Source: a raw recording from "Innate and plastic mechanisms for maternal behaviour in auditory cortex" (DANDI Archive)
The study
The authors image calcium in excitatory or inhibitory neurons of the auditory cortex of female mice while playing tones, recorded pup distress calls, or calls morphed in tempo. They ask how much cortical sensitivity to pup calls is innate and how experience with pups and oxytocin affect it.

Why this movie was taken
It is one of many recordings made to compare sound responses across stages of co-housing (naive, first retrieval, 24 hours later). This virgin female (C57BL/6), co-housed with a mother and litter and tested for retrieval every 12 hours, had just begun to retrieve pups. Morphed pup calls with changed inter-syllable intervals were played; the session name includes 61f, listed as a prototypical call, but its other codes are not explained. Sound times are not stored, so brightness changes cannot be matched to calls. Single grey panel, in vivo two-photon imaging: a calcium indicator (unnamed) in inhibitory neurons, brighter as calcium rises with firing. The clip is an excerpt (raw frames 488-721 of 820), about 59 s at about 0.26 s per frame, with a 3-frame running mean, light smoothing and fixed contrast. Motion and bleaching are uncorrected; orientation may be altered. Scale not recorded.

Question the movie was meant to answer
Do inhibitory neurons change calcium while morphed pup calls are played, and if so which cells and when?

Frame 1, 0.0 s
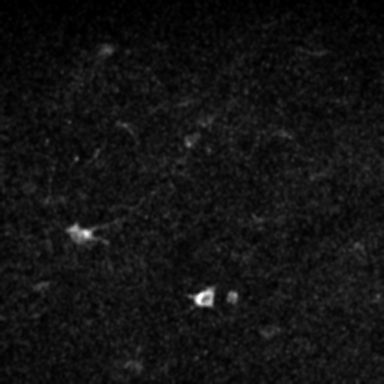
Inhibitory interneurons are a sparse minority in the auditory cortex, and here only they carry the calcium indicator. Their GABA controls when, and how strongly, nearby excitatory neurons answer sound. When an interneuron fires, calcium enters through voltage-gated channels, binds the indicator and raises its fluorescence, then is pumped out over hundreds of milliseconds or more, so the signal is a slow, smoothed report of spiking. This virgin female has just begun retrieving pups. Altering the gaps between call syllables probes whether these cells respond across tempos other than the natural one, and in other work cortical inhibition is reshaped as females learn about pups.

At the start, a few cells stand out. One multipolar neuron shows a bright soma, short dendrites and a long thin process reaching across the neuropil. A second has a bright cytoplasmic rim around a dimmer centre, as expected when the indicator is kept out of the nucleus, and a small, fainter profile lies beside it. Several other somata are barely visible, and short neurite segments pass through the plane. The bright cells may hold more calcium or simply more indicator; one frame cannot separate these, so their activity must be judged from changes against this starting level.

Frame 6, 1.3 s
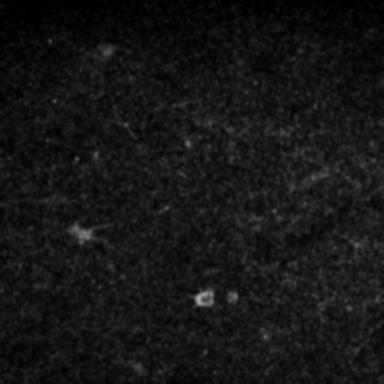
The two bright interneurons dim together over about a second, a fall that could mean calcium being pumped out after earlier firing, but that more probably comes largely from the brain moving along the depth axis. Calcium decay should fade a cell without redrawing it. Here the multipolar neuron loses its brightest somatic spot and most of its long process while a short stub near the soma stays visible, and the rim-labelled neuron loses its pointed process and becomes a rounder ring. Two faint somata above them shrink or fade, while neurite segments elsewhere in the neuropil become clearer, so a slightly different slice of these cells is probably being sampled.

The small profile beside the ring dims less, and the upper soma changes little. Some real calcium decline may be mixed in, but no cell shows a clear rise, so this interval gives no secure evidence of an inhibitory response. A convincing one would brighten a soma while its outline stayed the same.

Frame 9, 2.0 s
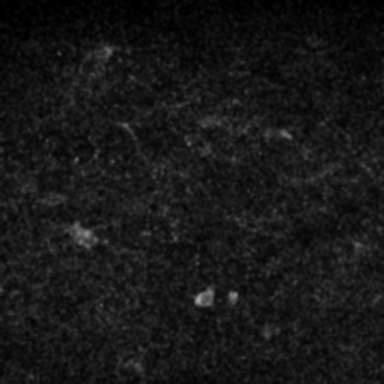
The imaged slice probably keeps shifting through the inhibitory network, because the cells change shape together rather than simply brightening. The multipolar neuron's soma spreads into a broader, patchier profile while the straight dendritic stub beside it fades out by 2.0 s. In the rim-labelled neuron, the dim nuclear centre becomes less distinct and a pointed corner reappears, as expected if the plane now cuts more cytoplasm and less nucleus.

Elsewhere, a thin curved neurite can be followed further and an oblique process fades. A short, elongated profile, probably a piece of dendrite or the edge of a soma, emerges from about 1.8 s. Calcium entry could brighten it, but its appearance during this wider redrawing favours movement into the plane.

The small profile beside the rim-labelled cell brightens slightly, yet its outline also changes to a wedge. A modest calcium rise there is possible, but no inhibitory response is secure.

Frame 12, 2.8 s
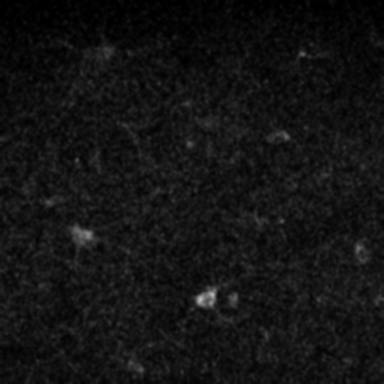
The imaging plane probably moves to another depth among the interneurons, mostly after 2.3 s, bringing new cell bodies into view. Near the edge of the imaged field, roughly level with the multipolar neuron, a soma that was only a faint smudge becomes a ring around a dim nucleus by 2.8 s. The elongated profile that emerged earlier opens into an arched rim, so it now looks like the edge of a soma rather than a piece of dendrite. A fine neurite also appears in the neuropil beyond it, while the curved neurite fades and the multipolar soma loses part of its outline.

The rim-labelled neuron is the best candidate for activity, because its cytoplasm brightens as its neighbour dims. Calcium entry after firing could do this, but its pointed process also becomes clearer and its neighbour turns from a compact wedge into a fainter, ring-like profile. Both would follow from cutting the pair at a new level, so an inhibitory response remains unproven.

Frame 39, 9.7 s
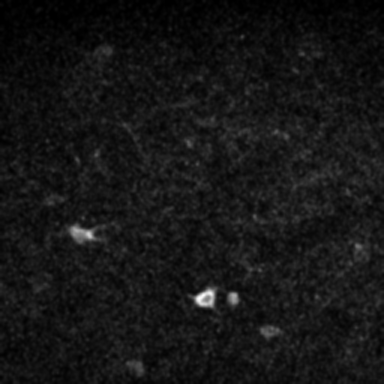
At least five interneurons brighten together, the strongest hint of calcium entry so far, peaking near 8.7 s, though movement still contributes. By 4.1 s a soma beyond the rim-labelled pair and a flattened, rim-shaped soma next to the multipolar neuron appear and the multipolar neuron shows diverging dendrites, while the edge soma and the arched soma fade, as expected if the slice shifts. Around 6.1 s the arched soma partly returns and those dendrites disappear, so the tissue probably moves back and forth.

The multipolar dendrites at 8.7 s resemble those at 4.1 s, yet the rim-labelled neuron, its compact neighbour, the newly revealed soma and the multipolar neuron are all brighter. The flattened soma leads them, more than tripling between 7.2 and 8.2 s and then fading while the rim-labelled cell is still rising. Shared or slightly staggered firing could do this. However, neurites also sharpen across the neuropil, so better centring of these cells in the plane is a strong alternative.

By 9.7 s the neighbour and the soma beyond it dim with similar outlines, compatible with calcium clearance, while the rim-labelled neuron falls only modestly around a clear nucleus. Coordinated inhibitory activity is possible but unproven.

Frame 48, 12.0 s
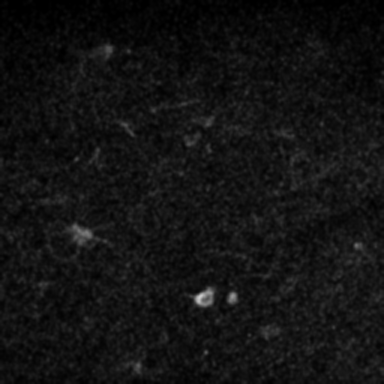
Interneuron brightness changes in two phases here, and only the first leaves much room for calcium clearance. Until 10.8 s the rim-labelled neuron stays bright while its compact neighbour and the soma beyond them fade. This could be calcium being pumped out of two cells but not the third, although the neighbour also blurs, as it would if it were leaving focus.

From about 11.3 s the rim-labelled neuron dims with much of its outline kept, while the neighbour recovers as a small, compact profile. Their opposite changes argue against bleaching, and could mean separate firing histories. However, the multipolar neuron swaps its upper dendrite for a lower one as its soma fades and loses definition, a rim-shaped soma profile opens in the neuropil, and several neurites sharpen. Movement to another depth therefore probably dominates the second phase. The neighbour's rebound also weakens the earlier reading of its fall as simple clearance, and no inhibitory response is secure.

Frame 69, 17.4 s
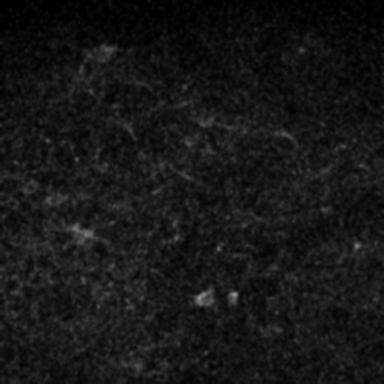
The rim-labelled interneuron probably clears calcium slowly over this interval, giving the best evidence yet of a change in activity. Its cytoplasm dims in steps from 12.0 to about 15.6 s, yet at 16.4 s it still shows a dim nucleus and a pointed process, much as it did at 12.0 s. A simple change of slice should have altered that outline more. Slow axial drift could still contribute, because the multipolar neuron's soma also fades while its upper dendrite replaces the lower one by 15.6 s.

By 17.4 s the neuropil has brightened, most obviously around and below the multipolar neuron, with new specks and sharper neurites. Calcium entry into many fine interneuron processes could do this, perhaps during shared network drive. However, a faint ring-like soma appears beyond the multipolar neuron, whose lower dendrite returns, and the rim-labelled cell turns patchy without brightening. Movement is therefore at least part of the cause, and a widespread inhibitory response remains only a possibility.

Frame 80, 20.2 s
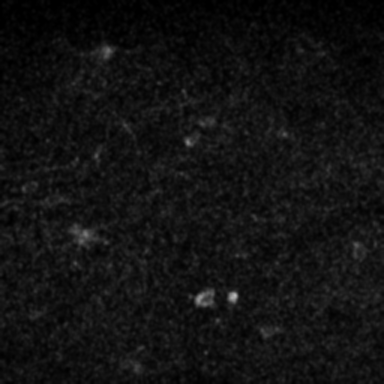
The compact neighbour of the rim-labelled interneuron is now the best candidate for calcium entry, although it pulses in step with the moving slice. It doubles by 18.2 s, dips by 18.7 s, climbs to a higher peak near 19.5 s and partly fades by 20.2 s. The neuropil and the small ring-like soma brighten, fade, return and fade again at nearly the same moments, so much of the pulsing is probably depth. Even so, when the neuropil and ring soma return at 19.5–19.7 s to much their earlier state at 17.7–18.2 s, the neighbour is brighter than before, so firing probably contributes. Its outline also tightens from a block to a round profile, so better centring in the plane remains possible. The rim-labelled cell changes less, brightening briefly near 19.7 s, and regains a clear dim nucleus, which weakens the idea that it was simply continuing to clear calcium.

The neuropil brightening now looks less like shared network drive, because it falls by 18.7 s, fully returns by 19.5 s and drops again as the small ring-like soma and the multipolar dendrites come and go. By 20.2 s a former bright spot near the edge of the imaged field has become a soma ringing a dim nucleus, further evidence of axial movement.

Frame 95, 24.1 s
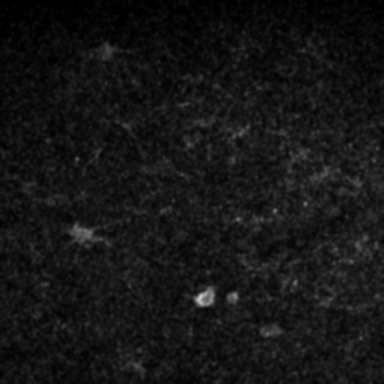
The compact neighbour gives the strongest case yet for a calcium transient, though its fall is uneven. It brightens again to a peak near 21.2 s, dims by about a quarter by 22.0 s, recovers slightly at 22.5 s and then loses more than half its brightness in about a second, staying small and fairly round until 22.8 s. Firing followed by calcium clearance could give the overall fall. But the brief recovery coincides with the brightest moment of the rim-labelled cell and of the soma beyond the pair, and by 23.6 s the neighbour's outline is less defined, so the slice also shapes the decay.

The rim-labelled interneuron follows a different course: its cytoplasm brightens from 21.5 s, peaks near 22.5–22.8 s and partly fades. The soma beyond the pair is clearest from 22.0 to 22.5 s, and the multipolar soma peaks last, near 23.3 s. Staggered firing could explain this order, but the multipolar neuron extends sharper dendrites into the plane from 22.0 s, so the slice may simply be passing through each cell's best depth in turn.

Between 23.6 and 24.1 s, neuropil on the side away from the multipolar neuron abruptly gains patches and specks, perhaps active axonal varicosities or neurites cut crosswise. The main somata do not brighten with it, and a mid-field soma pair blurs, so movement is the likelier cause.

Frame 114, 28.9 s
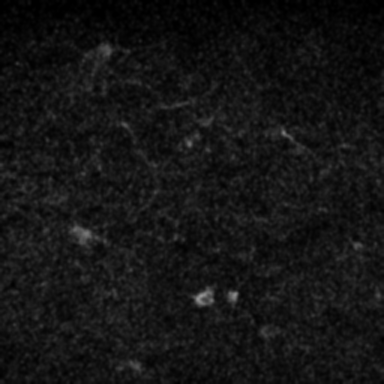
The rim-labelled interneuron brightens to a peak near 25.6 s and then dims over about 3 s, roughly the course of firing followed by calcium clearance. Its neighbour and the soma beyond brighten at the same moment, and the multipolar neuron's diverging dendrites become sharpest. The same combination appeared at 8.7 s, so these cells either fire together or, more probably, brighten together whenever the slice returns to a favourable depth.

The fall is less uniform. The neighbour dips at 26.6 s but is bright again at 27.4 s as the soma beyond stays faint, so some independent activity is possible. However, the neighbour shows a dim centre at 24.8 s and a bright, off-centre patch afterwards, so its brightness depends partly on where it is cut, which weakens the earlier case for its transient.

The neuropil specks are gone by 24.8 s without a matching somatic fall, and by 28.9 s a different neurite appears sharply while the multipolar neuron loses its upper dendrite. Both favour movement.

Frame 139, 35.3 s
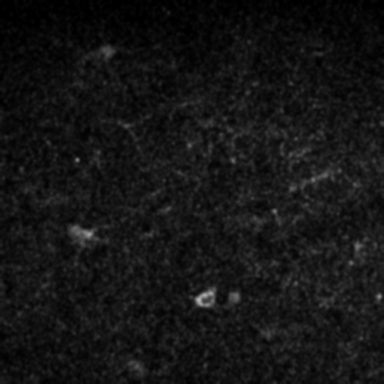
The imaging plane probably moves between two depths, and the rim-labelled interneuron and its compact neighbour change in opposite directions as it does. The neighbour is brightest near 30.5 s, while the rim-labelled cell is dim and its nucleus less distinct. At the same time the uppermost soma gains sharp branching dendrites, the arched soma reappears and the small ring-like soma beyond the multipolar neuron opens, so many cells are being cut at new levels.

The neighbour then dims in steps to about 40 percent of its peak by 34 s, slow enough for calcium clearance after firing. But from about 33 to 34.8 s the rim-labelled cell nearly doubles into a clear ring around its nucleus and the multipolar soma also brightens by more than half, as the upper dendrites and small ring vanish and the edge soma opens into a ring. The slice now resembles the one near 3 s, when both cells were about as bright or brighter, so axial movement could produce these changes without new firing.

By 35.3 s a beaded oblique neurite and scattered specks emerge in the neuropil away from the multipolar neuron, while the rim-labelled ring stays nearly unchanged. Local calcium entry into interneuron processes is possible, but tissue tilt bringing new neurites into that region seems likelier. No inhibitory response is secure.

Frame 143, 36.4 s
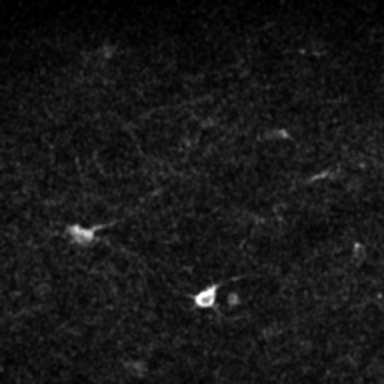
The rim-labelled and multipolar interneurons probably take in calcium together at the end of this interval, among the best candidates for firing so far, though movement accompanies the rise. The multipolar soma starts first, brightening by roughly a third by 35.8 s and doubling by 36.4 s. The rim-labelled cytoplasm changes little until 35.8 s, is about 40 percent brighter by 36.1 s and has doubled by 36.4 s, while its pointed outline and dim nucleus persist. Its compact neighbour stays faint, so the rise is not shared by every cell. A fine dendrite passing beyond the neighbour and short processes on other sides also appear; spikes spreading back into dendrites could light them with the soma.

However, the plane was already shifting. By 35.8 s the multipolar soma had become smoother and lost its bright spot, the arched soma was emerging, and neuropil specks were fading. The multipolar neuron's upper dendrite reappears from 36.1 s, in step with the rise in both somata. Better centring of both cells could therefore explain part of it. A decay with these dendrites still in view would favour calcium.

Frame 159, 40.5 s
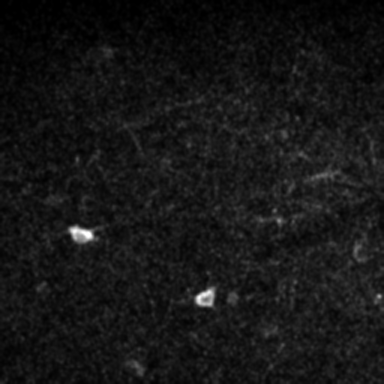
Several interneurons probably fire together here, giving the strongest evidence yet of an inhibitory response. The rim-labelled neuron fills with signal until its dim nucleus is almost hidden at 37.6–38.4 s, but much of its soma is at the display ceiling from about 36.6 to 39 s, so its true peak cannot be read. The compact neighbour peaks near 37.6 s, and the multipolar soma brightens strongly, also reaching the ceiling in places, as both its dendrites light far from the cell body, as spikes invading dendrites could do.

The falls are staggered, like calcium clearance after different amounts of firing. The neighbour dims first. The rim-labelled cell has begun dimming by 39.2 s, while the multipolar neuron's dendrites remain in view and its soma stays bright. This partly meets the earlier test and makes centring alone a weaker explanation for the rise at 36.4 s.

Movement still contributes: by 40.5 s those dendrites are nearly gone, the edge soma opens into a crescent and other neurites appear. Yet the surrounding tissue at 40.5 s closely resembles the slice at 35.8 s, just before the rise. There the rim-labelled soma is about 1.5 times and the multipolar soma about twice as bright as before, while the neighbour is unchanged, so depth alone does not explain these two cells. Sound and arousal are both possible drives, but these frames cannot separate them.

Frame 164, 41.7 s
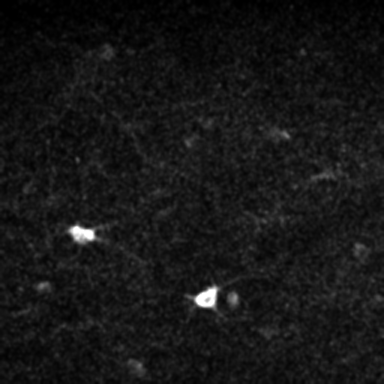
The interneurons brighten together again, probably through both renewed firing and a return of the slice to a favourable depth. The rim-labelled neuron rises steeply between 40.7 and 41.2 s, then holds level. Its cytoplasm thickens around a shrinking dim nucleus and fine dendrites emerge from its corners, as spikes spreading into them could produce. The multipolar soma brightens in step and regains its diverging dendrites by 41.0 s, while the compact neighbour lags, rising mainly from 41.2 s. That lag could reflect later firing.

Other cells point to movement. A faint soma near the multipolar neuron becomes clear by 41.2 s, the edge soma turns from a crescent into a diffuse disc, and a horizontal neurite breaks up and nearly vanishes by 41.7 s. Because brightness and dendrites return together so quickly, the dimming by 40.5 s was probably partly loss of centring, which weakens my reading of it as calcium clearance. Calcium may have stayed raised throughout, but no link to calls can be drawn.

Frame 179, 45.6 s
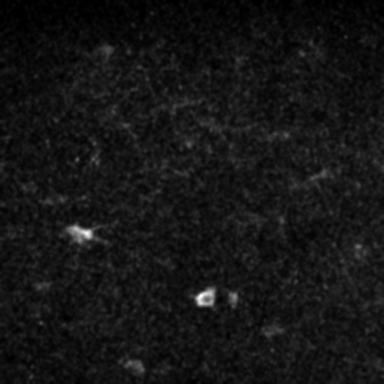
The rim-labelled and multipolar interneurons probably clear calcium over about 3 s, the most convincing decline so far after a shared rise. The rim-labelled cell is fullest near 42.5 s, then its cytoplasm dims in steps and its nucleus becomes distinct again, while its pointed corner and side process persist until 45.1 s. The multipolar soma dips by 43.5 s, partly recovers at 44.3 s as its dendrites sharpen, then dims again. At 45.1 s its dendrites are still in view, but the soma is about a third duller than at 42.5 s. This meets the test set at 36.4 s, and supports real firing behind the earlier brightening.

Movement still adds to it. The edge soma shrinks to a compact spot between 42.5 and 43.5 s and then becomes diffuse, and the multipolar rebound follows its dendrites. The compact neighbour goes the other way, gaining about a third to a peak near 44.5 s, and the soma beyond it stays raised, which argues against bleaching and against every cell losing focus together. By 45.6 s the neighbour narrows and dims as the rim-labelled cell loses its side process, so that last drop probably includes a change of slice.

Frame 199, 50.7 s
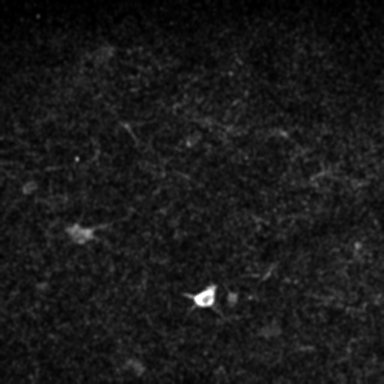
The rim-labelled interneuron probably fires again near the end of this interval, and this time it parts from the multipolar neuron. Its cytoplasm dims until about 47.1 s, is brighter by 47.9–48.1 s, dips until 49.2 s, then nearly doubles to its fullest at 50.7 s, around a still distinct nucleus. Fine processes now leave several corners, as they did near 41.7 s, and spikes spreading into them could raise their calcium too. The compact neighbour stays faint apart from a brief gain near 47.9 s.

The multipolar soma fades until about 47 s but recovers to its 45.6 s brightness near 49.7 s, as its dendrites come back into view, so part of that fading was loss of centring rather than calcium clearance. It then falls by about a third by 50.7 s, exactly as the rim-labelled cell climbs. Because the two cells brightened together before, this separation weakens the idea that one favourable depth explains both.

A member of the mid-field soma pair more than doubles for under a second near 48 s and fades again. It may have fired briefly, but the rim-labelled cell and neighbour also rise then, so a passing slice could do the same.

Movement remains a rival explanation. By 50.7 s the lower multipolar dendrite has nearly gone, the edge soma has opened into a ring, and a neurite has appeared beyond the neighbour, so the final rise is probably partly a change of slice.

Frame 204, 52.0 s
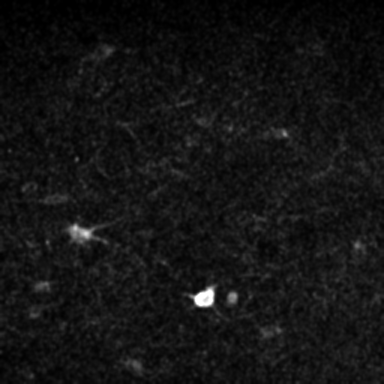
The rim-labelled interneuron probably takes in a little more calcium and then holds it, because its cytoplasm brightens further to about 51.5 s and stays bright as its dim nucleus shrinks, even while the slice around it changes. That persistence modestly favours continued firing over a brief lucky centring, although much of the cytoplasm is at the display ceiling and a cut with less nucleus would look similar. Its fine process curving beneath the compact neighbour is clearest around 51.2–51.7 s, then weakens.

The multipolar neuron recovers its lower dendrite by 51.2–51.5 s, and its soma brightens by nearly half by 51.7 s with sharper spots. The neighbour brightens later, from about 51.5 s, tightening into a round profile by 52.0 s. Staggered firing could give this order, so the separation of the rim-labelled and multipolar cells at 50.7 s was brief.

However, the neurite beyond the neighbour and nearby neuropil specks fade from 51.5 s, while an elongated profile above the multipolar neuron and small somata below it emerge. Axial movement therefore probably contributes to both later rises.

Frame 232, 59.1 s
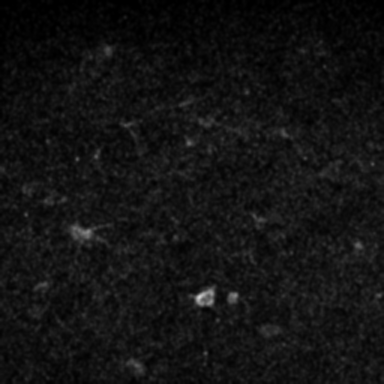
The rim-labelled interneuron and its compact neighbour probably fire together near 56 s, between two phases of calcium clearance. First the rim-labelled cell dims steeply, losing about two thirds of its brightness by 54.5 s as its nucleus reappears. The multipolar soma fades by about 40 percent. The neighbour instead brightens to 52.7 s before it too falls.

Then the neighbour climbs from about 55.3 s and the rim-labelled cell from about 55.8 s, and both peak near 56.3 s. The neighbour more than triples, to its brightest in this interval, while the rim-labelled cell nearly triples, almost regaining its 52.0 s level. Fine processes leave the rim-labelled cell's corners at the peak. Both multipolar dendrites are then long and sharp, yet the multipolar soma stays about a third duller than at 52.0 s. A well-placed slice without somatic brightening argues that this cell's calcium had really fallen, and that the rise in the other two was not simply focus. Movement still contributes, because several small somata and neurites appear at the same moment.

The pair dims again within about 2 s, the neighbour fastest, compatible with calcium clearance, and by 59.1 s the rim-labelled cell keeps its pointed corner but is dull. Nothing stored with the movie says whether calls drove this event.

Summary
Cortical interneurons release GABA that shapes when and how strongly nearby neurons answer sound. Their firing admits calcium, which the indicator reports as a slow brightening. Throughout, the imaged slice shifted in depth, redrawing somata and neurites and confounding many changes.

Until about 36 s, the rim-labelled neuron, its compact neighbour and the multipolar neuron rose and fell several-fold, but candidate transients near 8.7, 19.5–21.2 and 25.6 s coincided with focus changes. By 31 s the rim-labelled and multipolar cells were dim. From about 36 s both brightened strongly, reaching the display ceiling, and stayed high or rose again until about 42.5 s, with dendrites visible. They dimmed over the next 3 s. The rim-labelled cell rose again from 49.2 s to about 51.5 s, the multipolar cell less and out of step. Near 56.3 s the rim-labelled cell and its neighbour rose together about threefold while the multipolar soma stayed dull, and both then faded.

Uniform bleaching does not fit, because these cells rise and fall separately and the neuropil background stays nearly level.

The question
Partly. Inhibitory calcium probably changes, most plausibly in the rim-labelled and multipolar neurons from about 36 to 45.6 s, and in the rim-labelled neuron again around 49–54 s and, with its neighbour, near 56.3 s. The best test compares 35.8 and 40.5 s, when the rest of the tissue is cut at nearly the same depth. The rim-labelled soma is about 1.5 times and the multipolar soma about twice as bright at 40.5 s, while the neighbour is unchanged. At 56.3 s the multipolar dendrites are in full view beside a dull soma, so the rise of the other two cells is not focus alone. The neighbour also differs between similar slices, being about 1.5 times brighter at 19.5 s than at 30.0 s, but it is small and its shape changes with depth. Most other cells mainly follow movement. Without sound times, the movie cannot show whether calls, their tempo or their natural structure drove any change, or whether retrieval experience mattered.

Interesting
1. The rim-labelled and multipolar neurons share slow swings lasting seconds (correlation 0.84 across the movie). In another recording of this field they also rise and fall together after a quiet first 20 s. Common arousal, neuromodulation or synaptic input could drive both, or shared movement could inflate the match. In other work, individual somatostatin cells of auditory cortex go either up or down with arousal (PMC10216262). Confidence is moderate for a calcium contribution and low for cause. Test with motion-corrected imaging beside a calcium-independent fluorophore, with pupil and locomotion recorded and sound times stored.

2. The compact neighbour often diverges from the rim-labelled cell, for example around 30–34 s and at 41.7 s, yet joins it at 56.3 s without the multipolar cell. It might be another interneuron subtype or receive partly different input. Confidence is low, because its shape also changes with depth. Fast volumetric imaging, then staining for parvalbumin, somatostatin and VIP, would test this.

3. Fine dendrites appear as the somata brighten at 36–42 s. Spikes may carry calcium into them, which could influence plasticity. Confidence is low, because sharp dendrites also reappear beside a dull multipolar soma at 56.3 s. Image soma and dendrites simultaneously across depths while recording or evoking spikes.

